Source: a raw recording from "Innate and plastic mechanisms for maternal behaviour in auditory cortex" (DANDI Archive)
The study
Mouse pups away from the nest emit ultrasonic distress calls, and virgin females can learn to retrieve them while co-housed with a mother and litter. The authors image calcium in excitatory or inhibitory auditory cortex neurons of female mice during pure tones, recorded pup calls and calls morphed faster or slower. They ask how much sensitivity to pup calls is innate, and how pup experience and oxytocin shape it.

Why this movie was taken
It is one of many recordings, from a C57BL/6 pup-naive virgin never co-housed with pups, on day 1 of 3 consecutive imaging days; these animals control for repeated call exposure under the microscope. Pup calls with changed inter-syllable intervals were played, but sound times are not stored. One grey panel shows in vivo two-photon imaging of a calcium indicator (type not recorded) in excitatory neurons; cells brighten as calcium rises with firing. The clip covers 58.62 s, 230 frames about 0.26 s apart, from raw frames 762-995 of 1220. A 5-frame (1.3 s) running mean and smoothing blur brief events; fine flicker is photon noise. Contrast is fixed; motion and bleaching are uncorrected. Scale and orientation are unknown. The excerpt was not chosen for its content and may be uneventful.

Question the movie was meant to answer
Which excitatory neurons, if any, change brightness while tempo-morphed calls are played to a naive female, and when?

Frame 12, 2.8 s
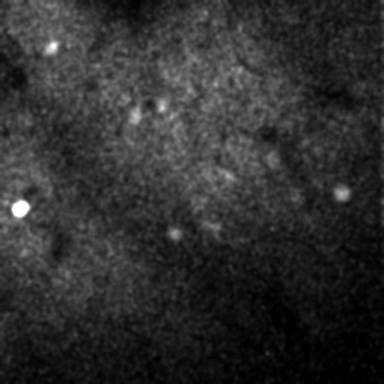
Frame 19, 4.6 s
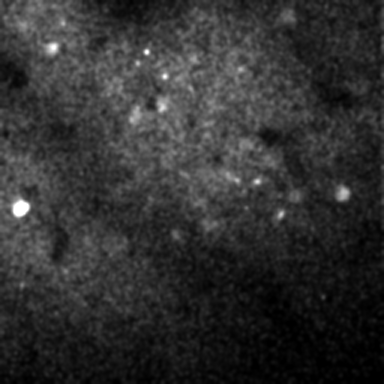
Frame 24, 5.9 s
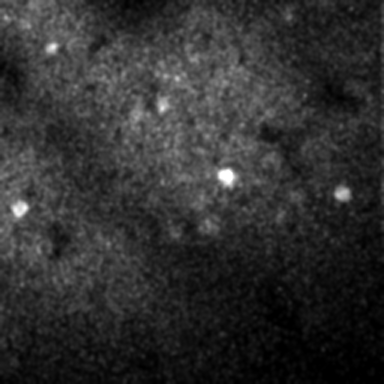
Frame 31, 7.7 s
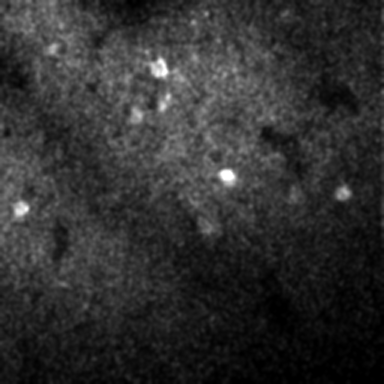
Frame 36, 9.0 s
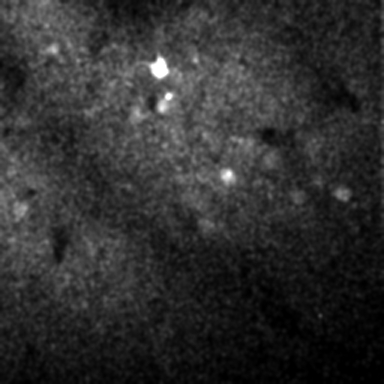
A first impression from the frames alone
Points at the margin and side process of the third neuron light up about 3 s before its soma bursts. Seen: at 4.6-4.9 s three tiny points surround a place where no soma is yet visible. When the third neuron fills in at 7.7-9.0 s, one of these positions lies at its soma margin and another appears to lie at the end of its thin side process. The margin point is bright again at 6.7 s, still before the soma. Inference: the neuron's dendrites, or boutons contacting it, gained calcium in at least two episodes before the cell fired. This could be subthreshold or locally regenerative dendritic input. Established: dendrites can have local calcium events without somatic spikes. The notes describe both sets of points but do not link them to one another or to the side process.

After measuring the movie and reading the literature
Tiny calcium points lit before one neuron's burst
In a mouse's hearing cortex, tiny bright points next to one neuron lit up about three seconds before one of its two bursts, but points elsewhere in the view flashed at the same time and such points did not generally come before bursts, so they are probably neighbouring nerve contacts caught in shared activity.

The points are real, but they preceded only 1 of the 2 bursts of this neuron, and as a general forewarning the idea fails: over six movies, 4 distinct points preceded a nearby soma event where chance predicts 4.03 (p=0.59). Prediction across the full raw file, sound timing and anatomy could not be tested.

Seen: in a pup-naive female's auditory cortex, three tiny points beside the third neuron rise by 1.1-1.9 dF/F at frames 18-19 and last about 2-4 raw frames. Drift is at most 0.2 px, and positive blobs outnumber negative ones 202 to 1. P3 lies at the soma margin and P2 near the tip of the side process; P1 lies outside the outline. The soma fires from about raw frame 31, some 3 s later. P3 returns at frames 24-28, still before the soma (corrected z 5.3); P1's return is marginal (2.7) and P2's absent.

The first episode is shared: five or six other points across the field light within 1-2 s. Whether a call triggered it is unknown.

Are the points part of this neuron? During the burst its two side processes stay lit, ranking 4 and 7 of 72 directions, but P1's direction ranks 64 and P1 sits at its surround. P1 is therefore unlikely to be on a shaft of this cell. P3 lit in another recording of the same field while the soma was silent. P2 remains ambiguous. Favouring the neuron's own input are P3's return, P2's position and a faint bridge to P1 at frame 30, though with P1 excluded that bridge ranks only 7-8 of 72. I give neighbouring boutons in a shared volley 55%, own spines or dendrites 25%, and chance proximity 18%.

Within this movie alone there are 3 preceding points against 0.87 expected (p=0.049), uncorrected and chosen after the fact. The five other movies give 1 against 3.17 expected.

The 5-frame mean blurs timing by about 0.5 s and cannot create a 3 s lead; the short excerpt and single plane can make a coincidence look like a link.

The nearest paper I opened, PMC6821494, reports rare spine and branch events without a proximal dendritic event, with known anatomy and faster imaging; PMC6664352 explains why such points are hard to assign. What is left here is a single well-measured sequence. The source paper was not readable, and the record mentions nothing similar. I withdraw the earlier P1 counterexample and the double-counted hits.

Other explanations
1. The neuron's own spines or dendrites with local calcium before it fired (about 25%), most plausible for P2 and P3. For: P2 at the process tip (direction rank 4 of 72, 99th percentile at its radius); P3 touches the soma and returns before the burst; faint P1-soma bridge at frame 30 (85-100 on line against 44-57 beside it). Against: with P1 itself excluded, the bridge direction ranks only 7-8 of 72 (the earlier rank 1 in a check included P1); P1 dark during the burst; P3 active without this soma. A spine without visible shaft cannot be excluded.
2. Chance neighbourhood within the volley (about 18%). For: pooled null result; case picked after the fact among 21 soma-scale events. Against: main movie alone has 3 distinct preceding points, 0.87 expected, p=0.049 uncorrected.
3. Noise, motion or processing artefact (under 2%). Against: 2-4 raw frames, shift at most 0.2 px, only 6 of 948 random lit sites exceed corrected z 4 in frames 24-29.

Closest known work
Nearest opened: PMC6821494 (passages). Same: spine or branch calcium events without a detected event in the proximal dendrite or trunk; soma imaged with dendrites. Differs: motor cortex during a task, known anatomy, 15 Hz; isolated events rare, and independent activity often outlasted a global event. Left as new: one sequence of unidentified points before one burst in auditory cortex, which is not a new mechanism.
PMC6664352 (opened in passages): review. Same: localized spine calcium as synaptic input, bouton calcium as presynaptic activity, ambiguity of a single compartment. Differs: no such sequence in the passages read.
Not opened, abstracts only: PMC5928246 (auditory cortex imaging to single spines), PMC9233502 (auditory cortex dendrites in learning), PMC6974354 (soma-tuft coupling in visual cortex).

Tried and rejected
Corrections to my first version: (a) I said P1 and P3 alone re-fired before the burst; before soma onset only P3 does so clearly. (b) I used a point 4-5 px from P1 in rec_15980685 as a P1 event; it is a different site (P1's exact site z 2.0 there, and that site is z 1.6 in the main volley), so it is withdrawn. (c) The 6 pre-burst hits counted the same points twice; distinct points number 4. (d) The rank-1 ray toward P1 included P1 itself.
Rejected: motion or shot noise as source; one axon carrying all points, since onsets are staggered by about 1-1.5 s and seed maps show isolated points; a rule that points precede bursts. Unresolved: beads over and beside the central cell (224,177) at frames 13-20 before its frame-21 burst could be its own early filling or the volley. The early soma rise is not secure: 5% of random discs rise by 50 or more units against 79 for the soma.
Processing: the excerpt hides whether points usually precede bursts in the remaining raw frames. The 5-frame mean spreads events by up to 0.5 s each way, too little to create the 3 s lead, but enough to blur P1's second rise into the burst onset. A single optical plane cannot separate overlying axons from the cell's own processes.

